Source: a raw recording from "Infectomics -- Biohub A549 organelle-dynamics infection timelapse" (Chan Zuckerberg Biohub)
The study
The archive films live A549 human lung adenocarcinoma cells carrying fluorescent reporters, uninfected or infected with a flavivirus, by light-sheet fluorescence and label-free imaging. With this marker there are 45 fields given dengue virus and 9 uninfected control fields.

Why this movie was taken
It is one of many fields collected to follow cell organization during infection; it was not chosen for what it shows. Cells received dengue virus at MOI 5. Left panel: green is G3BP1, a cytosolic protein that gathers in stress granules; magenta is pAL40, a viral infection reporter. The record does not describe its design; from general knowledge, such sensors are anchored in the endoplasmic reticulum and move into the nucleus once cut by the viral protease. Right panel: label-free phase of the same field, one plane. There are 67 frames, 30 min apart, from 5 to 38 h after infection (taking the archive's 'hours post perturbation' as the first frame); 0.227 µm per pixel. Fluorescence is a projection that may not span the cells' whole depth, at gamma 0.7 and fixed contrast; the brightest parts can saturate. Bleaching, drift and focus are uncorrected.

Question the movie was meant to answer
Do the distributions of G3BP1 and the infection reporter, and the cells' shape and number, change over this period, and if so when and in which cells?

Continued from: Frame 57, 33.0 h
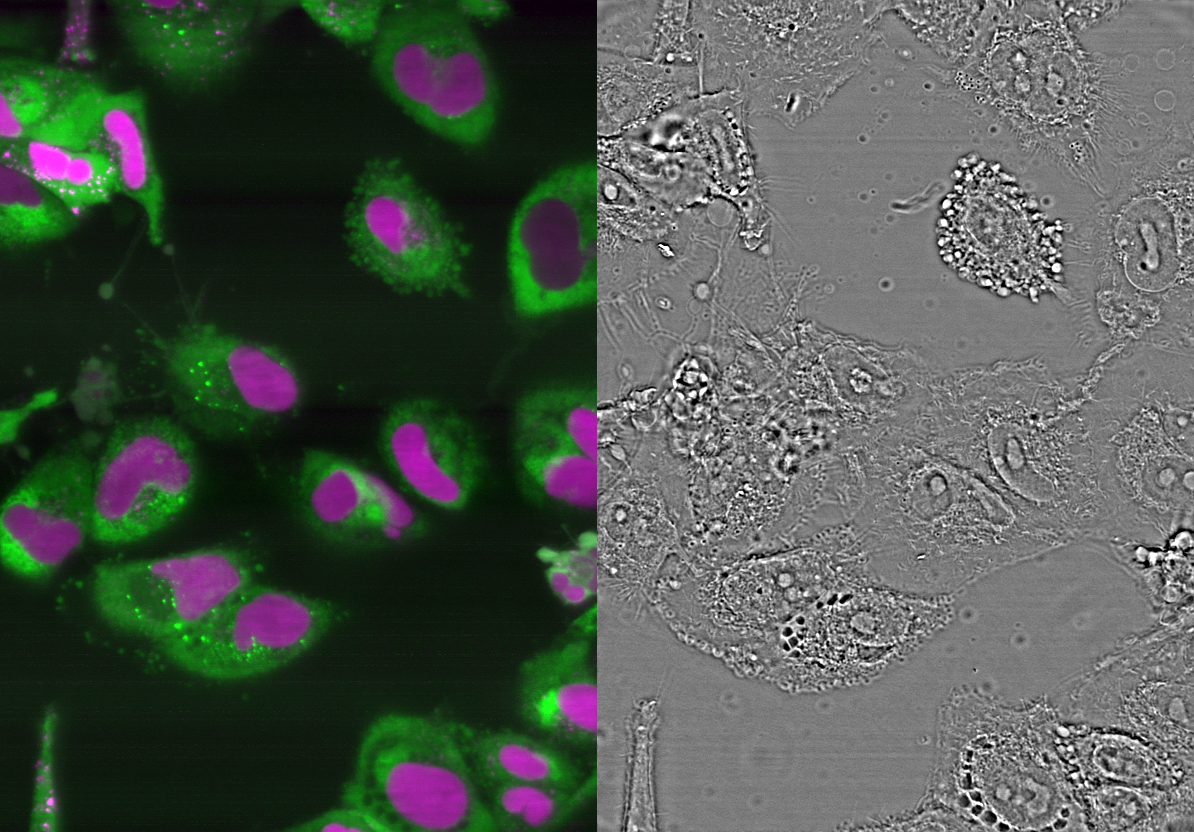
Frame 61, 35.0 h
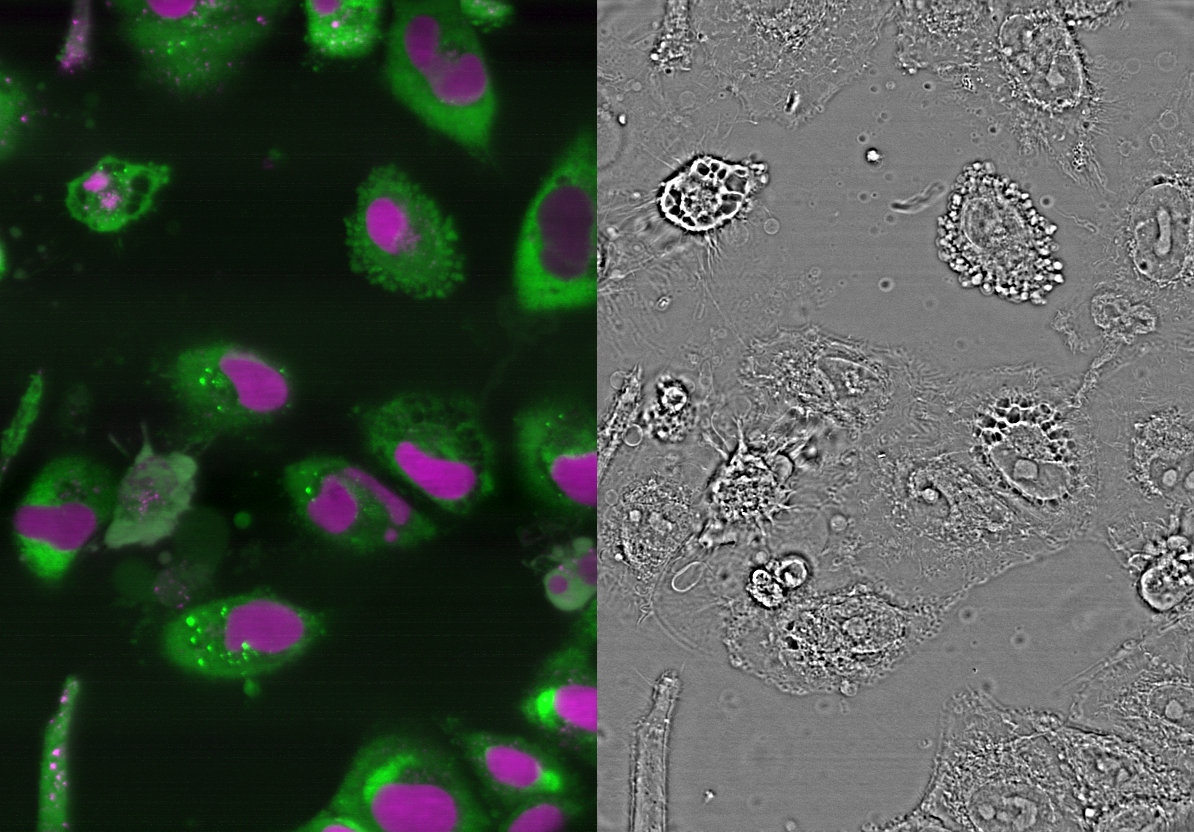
Death now spreads among the attached cells, including two with G3BP1 foci. The cell beside the lower-edge cell rounds by 33.5 h with foci still present, loses most G3BP1 by 34.0 h, then leaves a faint ghost. The left cluster's lower survivor rounds by 34.0 h. Its reporter then appears throughout the cytoplasm, and nuclear exclusion is lost by 35.0 h, suggesting failure of the nuclear barrier, then of the plasma membrane. A lytic end is likely, though late apoptosis could look similar.

At the upper-left corpse, one reporter-bright cell vacuolates from 34.0 h and shrinks around a fragmented-looking nucleus. Its neighbours leave the view by 34.5 h, by detachment or migration.

Stress elsewhere is not yet lethal. The middle bridge cell, whose G3BP1 foci came and went around 16–18.5 h, fills with vacuoles that crowd its nucleus, whereas a lower-right cell loses its vacuoles as G3BP1 condenses beside its nucleus. The indented-nucleus bridge cell's mass gives way to small foci, and the lower-edge cell's foci coarsen, as dynamic condensates would.

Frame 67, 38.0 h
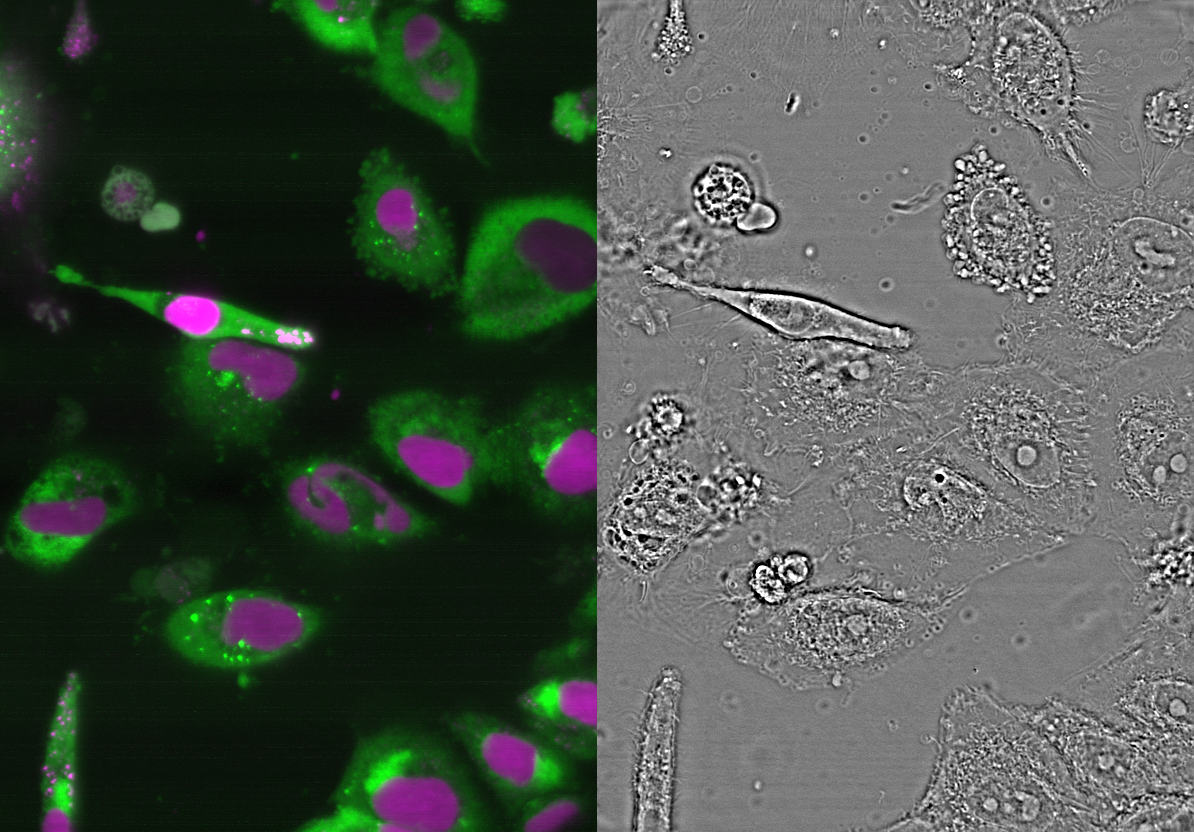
Death, recovery and migration continue side by side. The left cluster's rounded survivor loses its remaining G3BP1 and reporter by 35.5 h, an abrupt leak that supports a final membrane rupture. The vacuolated upper-left cell alternates between bleb-covered and smoother outlines until 37.0 h, then loses most G3BP1 by 37.5 h and leaves a dim ghost with a swollen bleb. Its cortex thus stayed contractile until late, probably just before lysis.

The middle bridge cell instead clears its vacuoles by 37.0 h and flattens, so even severe vacuolation is reversible. The left-edge cell begins to vacuolate as the film ends.

The leftmost bridge cell's foci gather in its nuclear hollow by 38.0 h, and the blebbing cell acquires its first clear foci around 37.5 h, probably stress granules. A very reporter-bright cell arrives at 35.5 h and elongates over the leftmost bridge cell, G3BP1 still diffuse. Cells cover about 42% of the field at 25–30 h but 29% now, whereas in four uninfected fields, all from one well, cover is unchanged or higher than at the start, G3BP1 stays smooth and nuclei stay no brighter than cytoplasm. This ties the nuclear reporter, the condensates and probably the cell loss to infection, without showing what kills any one cell.

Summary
Dengue replicates at ER membranes. Its protease could release the reporter into nuclei, while sensing of viral RNA could stall translation and condense G3BP1 with mRNA into stress granules. At 5 h, G3BP1 is smooth and the reporter is mainly in perinuclear puncta. The median nucleus-to-perinuclear reporter ratio is about 0.8 to 7.5 h, 3 at 11 h and 7 by 16–19 h, while three cells divide between 8 and 10 h. G3BP1 foci first appear at 15 h in the left column and at 16 h in the middle bridge cell, and disperse within about 3 h. Condensation returns from 17.5 h and spreads between 20 and 24.5 h as foci, perinuclear masses and rings, many of which disperse or change form. The first clear death comes at 25 h, in a cell whose G3BP1 patch had faded. Several cells vacuolate around 30 h. One vacuolated, reporter-bright cell divides at 31–32.5 h, while deaths accumulate from 31.5 to 37.5 h by blebbing, shrinkage and leakage. At 38 h, survivors include flattened, recovered cells and reporter-bright migrants.

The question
Yes, for this field. Nuclear reporter rises in most cells (5.0 versus 13.5 h), and G3BP1 condenses later, in only some (24.5, 30.0 and 38.0 h). Four uninfected fields, all from one well, show neither change: their nuclear ratio stays near 0.7–1.2 and G3BP1 smooth; a second infected well shows both. This supports infection as the cause, and an ER-anchored sensor of this kind entered nuclei about 8 h after dengue infection elsewhere (PMC9640912). Nuclear reporter precedes condensation but does not predict it, since equally or more reporter-bright cells stay diffuse. Six of the seven cells clearly seen to die had held condensates, but so had several survivors. Shape changes through division, blebbing, migration, vacuolation and death. Cell cover rises from 34% to 42% by 25–30 h, then falls to 29%; it is unchanged or higher at the end in the uninfected fields. Migration across the edges prevents a true count. Cleavage, translation and the cause of each death remain unmeasured.

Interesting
1. Vacuolation is reversible and does not bar division. The leftmost bridge cell fills with clear compartments by 30.0 h and loses them by 32.5 h; the middle bridge cell also recovers, and a vacuolated lower-right cell divides. Confident in the recovery, not in the organelle. Swollen ER or macropinosomes are candidates. ER-lumen and endosome markers and dextran uptake would separate them.

2. G3BP1 repeatedly gathers in the nuclear hollow, then disperses. One bridge nucleus remains deeply curved at 38.0 h after its mass breaks up, so the mass is not needed to maintain the bend. Stress granules collecting near the centrosome are plausible, but in hepatoma cells dengue suppressed granules (PMC5225315), so their identity is open. Staining for eIF3, poly(A) RNA, double-stranded RNA and centrosomes, with nocodazole or cycloheximide, would test this.

3. Very reporter-bright, slender cells migrate with diffuse G3BP1 (30.0, 38.0 h). They could be suppressing granules, expressing more reporter, or simply be thicker. Slender motile cells also occur uninfected, so the shape is probably not viral. Moderately confident in the association. Tracking many fields, staining viral antigen and challenging with arsenite would tell.

